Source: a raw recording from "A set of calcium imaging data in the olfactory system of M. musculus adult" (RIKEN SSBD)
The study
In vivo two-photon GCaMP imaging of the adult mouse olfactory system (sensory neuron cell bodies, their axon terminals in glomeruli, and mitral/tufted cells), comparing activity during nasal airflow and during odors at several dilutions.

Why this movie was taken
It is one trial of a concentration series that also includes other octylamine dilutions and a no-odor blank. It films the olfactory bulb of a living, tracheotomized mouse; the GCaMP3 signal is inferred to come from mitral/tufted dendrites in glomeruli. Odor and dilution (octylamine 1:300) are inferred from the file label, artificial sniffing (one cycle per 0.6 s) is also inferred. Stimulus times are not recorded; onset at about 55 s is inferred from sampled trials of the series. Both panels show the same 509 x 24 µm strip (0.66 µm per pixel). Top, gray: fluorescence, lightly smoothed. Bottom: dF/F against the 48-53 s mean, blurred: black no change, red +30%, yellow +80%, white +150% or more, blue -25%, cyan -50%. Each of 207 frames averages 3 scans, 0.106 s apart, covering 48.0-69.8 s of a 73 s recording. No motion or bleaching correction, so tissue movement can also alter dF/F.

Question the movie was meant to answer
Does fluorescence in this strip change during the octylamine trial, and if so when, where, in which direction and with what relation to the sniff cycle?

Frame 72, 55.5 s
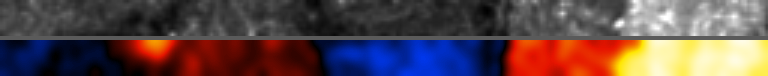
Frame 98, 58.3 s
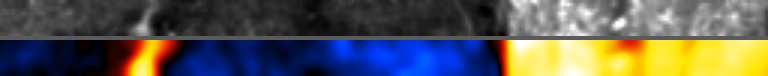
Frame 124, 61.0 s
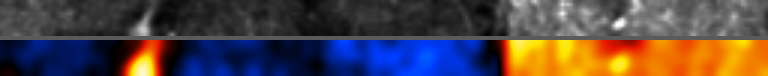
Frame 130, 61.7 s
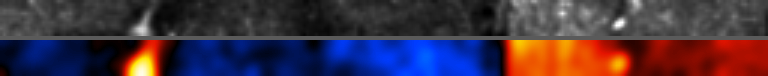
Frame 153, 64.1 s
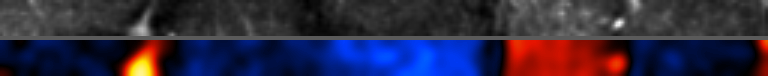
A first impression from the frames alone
Glomerulus-scale suppression that abolishes the sniff rhythm and outlasts the odor-evoked excitation by more than 8 s. Seen: the central domain falls from its resting beat of about +/-10% to about -20% by 56.4 s. It loses almost all sniff modulation and is still near -20% at 69.8 s. By then the far-end glomerulus has collapsed, undershot and recovered, and the adjoining glomerulus is almost back to baseline. The loss ends sharply at both borders. Established: mitral/tufted cells can be inhibited through periglomerular or short-axon cells, and sensory axons can themselves show inhibitory responses. Inference: loss of both mean and rhythm suggests that the airflow-driven input was gated off, for example by silenced sensory axons or lasting presynaptic inhibition, since a fixed offset would leave the rhythm intact. The long outlasting is hard to explain by lateral inhibition that depends on the neighbours' ongoing drive. Notes report a dose-graded loss across the series, which argues against pure drift.

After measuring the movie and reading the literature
Strong odor silences one glomerulus for many seconds
In 2 of 4 octylamine trials from one mouse, the two strongest doses, one patch of the brain's smell-processing center dimmed and almost stopped beating with the artificial sniffs for about 8 seconds after its neighbor's odor response had ended, until filming stopped; the two weaker doses dimmed it only partly and it recovered.

First, what could not be tested: no axon recording, drug, reference channel, airflow trace or odor sensor exists here, so the cause is open. All data are one strip in one mouse, one trial per dose, and the blank itself shows a dip.

Mitral and tufted dendrites in a glomerulus can beat with each sniff without odor, since airflow drives sensory axons (established; PMC13116878). The central domain has the largest such beat in the strip, amplitude 7%. In 2 of 4 odor trials, 1:300 and 1:100, octylamine removes nearly all of it. At 1:300 the domain departs from its rhythm at 55.1 s, reaches -21%, and its beat falls to 0.2-0.6%. No other frequency takes over, and other domains still beat, so sniffing continues. It stays silent about 8 s after the excited end glomerulus collapses, until the film ends. All 23 small columns of the domain lose over 70% of their beat in both strong trials, and none do late in the others. Landmarks hold within 0.7 px, no pixels are clipped, and dimming alone would spare most of the beat.

Weaker doses are graded and reversible: 1:2700 loses about three quarters of the beat, 1:8100 half, the blank a third. The blank dip, timed to the odor window, may be trace odor or a flow change; it makes the low end of the dose curve unreliable.

Mean and beat fall on one line (r = 0.987, 50 windows; 0.974 in 21 windows without silent trials or baseline). I infer loss of a mostly sniff-locked excitation, probably at the input, in line with paired glutamate and calcium imaging (PMC8059884). Against this: baseline fluctuations follow a different slope, two domains fit poorly, the ratio leaves room for a tonic part, and postsynaptic inhibition with a threshold would look alike.

The first reader's two arguments are weaker than stated. An offset need not spare the rhythm. The neighbour was not at rest late on: its beat was doubled. Yet filmed neighbours do not set the silence: at similar neighbour levels the domain is anywhere from unaffected to silent. Lingering octylamine might explain the duration, but the other excited glomerulus had fallen below baseline just after odor, which argues against it.

Suppression growing with concentration is known (PMC11908152). What remains as new, in what I could read, is the near-complete and outlasting loss of the airflow beat, in 2 of 4 odor trials. The likely source, Iwata et al. 2017, could not be opened and may show it.

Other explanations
1) Postsynaptic or lateral inhibition, including from unfilmed glomeruli: 0.35. For: E rises about 0.1-0.2 s before C departs. Against: C is not set by filmed neighbours. At B of about +5 to +16%, C ranges from +0.3 to -20.7%, and B is lower at 1:2700 (43.9%) than 1:8100 (54.8%) with E equal (66.3, 66.9%) while C is more suppressed. 
2) Presynaptic GABA-B/dopamine inhibition: part of input loss, not separable here. 
3) Duration - residual odorant: 0.45. For: B stays driven at 1:300 and 1:100. Against: E, also strongly odor-excited, is below baseline (-7 to -8%) at 62-65.5 s in both strong trials, and at 1:8100 C recovers while B is still +10%. So B is a poor odorant gauge, and I give this less weight than in my first draft. Versus lasting receptor block, desensitization or circuit inhibition: untested. 
4) Focus or movement: under 0.03. Neighbouring images correlate 0.94-0.96 late and 21% dimming would keep about 79% of the beat. Against me: C's own image correlation drops to 0.78 during odor and there is no reference channel; loss of active dendrites predicts this too. 
5) Bleaching or clipping: under 0.01. 
6) Flow change at valve switching: could explain part of the blank dip; L, M, E and B keep their beat in the blank. Trace odor is the alternative; not separable.

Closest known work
Nearest opened: PMC8059884. Same: mitral/tufted glomeruli, suppressive calcium nearly always paired with glutamate suppression; concentration lowers inhalation coupling. Differs: that coupling loss is in glutamate responses of odor-responsive glomeruli; passages read do not show a clean-air beat abolished past odor offset. PMC11908152 (opened, 16, 27): many glomeruli more suppressed at higher concentration; no sniff-beat loss or after-effect in passages read. PMC6597857 (opened, 29): artificial inhalation, suppressed mitral/tufted cells, brief post-odor transients put down to incomplete clearance. PMC7335155 (opened, 25): sensory-neuron antagonism, inhibitory responses noted in glomeruli; input only. PMC3578271 (opened, 26): inhibited juxtaglomerular cells; argues the contrary, that inhibition arises in the glomerular network. PMC4801895 (opened, 32): slow inhibition from the parent glomerulus, fast from surround. PMC13116878 (opened, 17): airflow-driven basal activity allowing graded decreases. PMC7378796 (opened, 20): sniff-locking of input and output neurons. PMC3610170, PMC4219419 (opened, 28, 30), PMC8127944 (opened, no match, 34): nothing closer in passages read. Left as new: near-complete, outlasting loss of the airflow beat in one glomerulus in 2 of 4 odor trials, with mean and beat falling together.

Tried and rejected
Rejected: lateral motion (19), saturation or repeated frames (8), black-level clipping and a shifted sniff frequency (37), colour decoding (gray panel agrees, 18), pure dimming (13), filmed neighbours alone setting C (23, 37). Averaging: 3-scan means at 0.106 s give about 5.7 frames per sniff, the same before and after odor and in domains that keep beating, so they cannot create the loss. The 48-53 s baseline sets the percentages, not the beat loss. Blur (4 um) can soften borders only. The 24-um strip hides the rest of the glomerulus and the excerpt hides recovery. Undecided: onset order as a test of direct versus lateral inhibition, since C reveals loss only when its next peak is due. Trial order unknown. My first draft used B's late drive as support for residual odorant; E and the 1:8100 trial weaken that.

